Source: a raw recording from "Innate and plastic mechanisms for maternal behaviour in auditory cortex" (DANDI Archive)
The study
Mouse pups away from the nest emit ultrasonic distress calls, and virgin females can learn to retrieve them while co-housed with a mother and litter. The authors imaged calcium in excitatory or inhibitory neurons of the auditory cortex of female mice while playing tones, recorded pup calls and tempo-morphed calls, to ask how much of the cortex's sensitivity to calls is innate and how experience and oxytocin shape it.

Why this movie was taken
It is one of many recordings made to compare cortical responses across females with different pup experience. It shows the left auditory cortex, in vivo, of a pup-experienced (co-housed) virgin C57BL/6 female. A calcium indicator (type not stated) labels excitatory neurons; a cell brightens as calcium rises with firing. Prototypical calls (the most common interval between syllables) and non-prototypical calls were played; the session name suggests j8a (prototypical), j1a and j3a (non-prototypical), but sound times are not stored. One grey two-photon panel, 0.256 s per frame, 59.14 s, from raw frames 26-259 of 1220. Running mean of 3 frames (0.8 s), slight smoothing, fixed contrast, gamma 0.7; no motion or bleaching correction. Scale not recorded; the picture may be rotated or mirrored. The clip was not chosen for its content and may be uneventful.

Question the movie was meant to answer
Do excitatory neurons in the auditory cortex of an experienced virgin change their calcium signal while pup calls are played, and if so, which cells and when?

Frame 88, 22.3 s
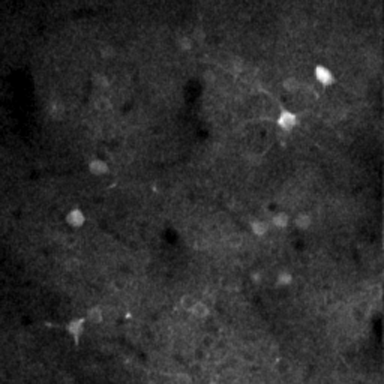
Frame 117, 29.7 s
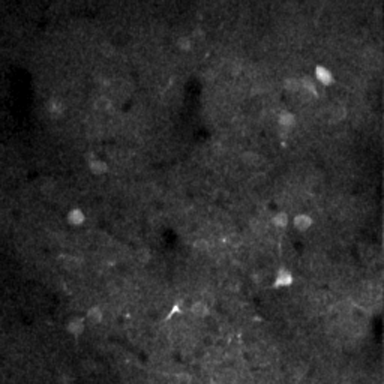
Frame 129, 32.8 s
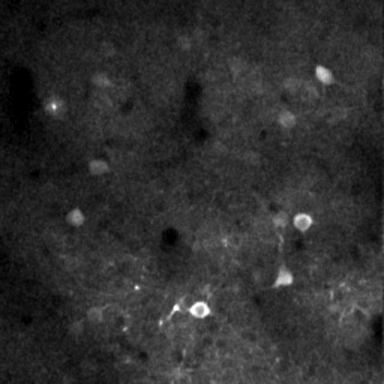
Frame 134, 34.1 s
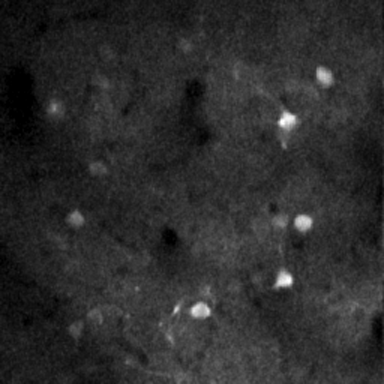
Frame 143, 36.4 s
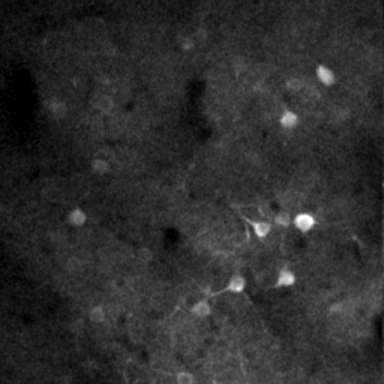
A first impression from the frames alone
A dendritic bead of one neuron lights up before the cell's bursts, and also without one. Seen: the same bead is visible at 21.8 s, just before the burst at 22.3 s. It returns at 29.7-30.2 s with a faint stub joining it to a still-dim soma, about 3 s before the burst at 33.0-33.8 s, when the stub fills strongly. It appears again at 45.6-46.6 s with the soma near its dimmest, 4-5 s before the burst at 50.7 s. Established: dendrites can take up calcium locally through NMDA receptors or local spikes without somatic firing. Inference: this may be an input site or branch whose activity precedes or primes firing, and a back-propagating spike would not explain the bead when the soma is dim. Three cases are few, the lead varies from under 1 s to 5 s, and a crossing axon could produce the same spot. The notes did not report it.

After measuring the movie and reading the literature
The flashing bead probably belongs to another neuron
A bright bead below a nerve cell in a mouse's hearing cortex looked like part of that cell lighting up before it fired, but 9 of its 11 flashes came without a response in that cell and with a blurred shape and thin processes of their own, so it most likely belongs to a second, overlapping neuron.

A neuron at upper right of this auditory-cortex field seems to have a short stub ending in a bead. The first reader saw the bead light before bursts and proposed a dendritic site that precedes or primes firing.

The decisive anatomical test, a z-stack showing which body the bead joins, cannot be run here. Everything below concerns one bead and one soma in one mouse, in three one-minute clips.

The bead is real: 4 transients in the main movie, 11-19 times the spread of control spots, with little displacement. Three start 1.8-4.9 s before a burst; the fourth starts about 0.3 s after one.

What fails is ownership. Two other recordings show the same field (mean images correlate at about 0.95). Over the three clips, 9 of 11 bead events occur without a soma rise, including 4 of 4 in a clip with no detected soma burst. That alone would also fit local dendritic events. Two further results separate the readings. First, the soma's own dendrites rise in 8 of 8 bursts (4 of 4 in the main movie, which was not used to draw them), while the bead rises in 2 of 8, each time late. Second, bead events bring up a blob beside the soma and a thin process down-left, leaving the soma centre unchanged. A mask taken automatically from one clip follows the bead in the other two (r 0.49 and 0.44; 1 of 300 displaced copies did as well in each) and not the soma (-0.13, 0.07).

Results against this are weaker. Bead and soma correlate at 0.25-0.27 in two clips; two bursts coincide with bead events (P 0.29); the remote process is faint at some single events; one fragment fails in two clips; and its join to the bead shows only in a regression map.

The best explanation, inferred, is a second labelled neuron overlapping in depth. One optical plane has finite thickness, so a defocused body or trunk can form the 'stub' and an in-focus dendrite the bead. The running mean blurs timing but cannot create this footprint.

Prediction of bursts is not established: 5 of 11 onsets are followed by a burst within 5.1 s (P 0.02-0.03), but only 1 of 11 within 3 s, and this is one cell among 19 tested. Sound times are missing, so common drive is untested.

The source paper was not readable; the record mentions nothing similar. The nearest paper opened, PMC6974354, warns that other neurons' dendrites can mimic local dendritic signals. Nothing new remains beyond a further example, and a caution for drawing regions around this cell.

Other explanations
(a) Isolated events in a branch of the bright neuron (the first reader's reading): about 4%. For: the stub appears to touch the soma; no z-stack. Against: 9 of 11 events without the soma, a blob plus remote process lighting together, and soma bursts that fill the cell's other dendrites in 8 of 8 cases but the bead in at most 2 of 8.

(b) Crossing dendrite or axon of a neuron whose body is far away: about 5%. It is a variant of 'another cell'. Against: the blob, roughly 15-20 px wide and similar to a soma or thick trunk, lights with the bead.

(c) Motion, noise or processing: under 1%. Peaks are 10-36 control SD and shifts at the peaks are at most 0.55 px in main and about 1 px elsewhere. The 3-frame mean blurs timing by about 0.5 s but cannot move light sideways by 25 px or make events in separate movies. The picture is a single optical plane, not a z-projection, yet its finite depth can merge two cells at different depths; that is the favoured cause.

(d) The bead predicts or primes bursts: not established. At a 5.1 s window 5 of 11 onsets are followed by a burst (P 0.02-0.03); at 2 and 3 s 1 of 11 (P 0.62, 0.77); at 7.7 s 6 of 11 (P 0.03). The window came from the claim, and among 19 cells one such P is expected by chance. Shared sound drive is untestable without sound times.

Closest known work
PMC6974354 (opened, passages), nearest: states that contamination from axons or dendrites of other labelled neurons may lead to local signals detected in single dendrites, and excludes overlapping dendrites after reconstruction. Same pitfall; differs in visual cortex layer 5 and in having 3D reconstructions. Nothing is left as new beyond one more example in auditory cortex.

PMC8815790 (opened, passages): false transients from neighbouring cells, axons and dendrites, told apart by footprints not matching the neuron. Same logic; it is an unmixing method for somatic traces.

PMC6664352 (opened, passages): review on interpreting calcium signals in soma, axon and dendrite; general background.

PMC9233502 (abstract only): dendritic plasticity in auditory cortex layer 2/3; different question.

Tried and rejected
Motion and noise as causes. Bead leads bursts: main alone 3 of 4, P 0.07; pooled P 0.02-0.03 only at windows of 5 s or more, and 1 of 19 cells. Bead as back-propagation from the soma: 2 of 8 bursts, coincidence P 0.29. Hand-drawn path across movies (r 0.54, 0.62, 0.41) was drawn after seeing all maps, so it was replaced by a mask from one movie only. An early small dendrite disc rose clearly at few bursts (-11 to +704); a fuller mask rose at 8 of 8, but it was taken from rec_15980610, so only the 4 of 4 bursts in main are independent of its making. Neuropil periodicity as a stand-in for sound times: no consistent period. Not possible here: unaveraged frames, all 1220 frames, a z-stack.

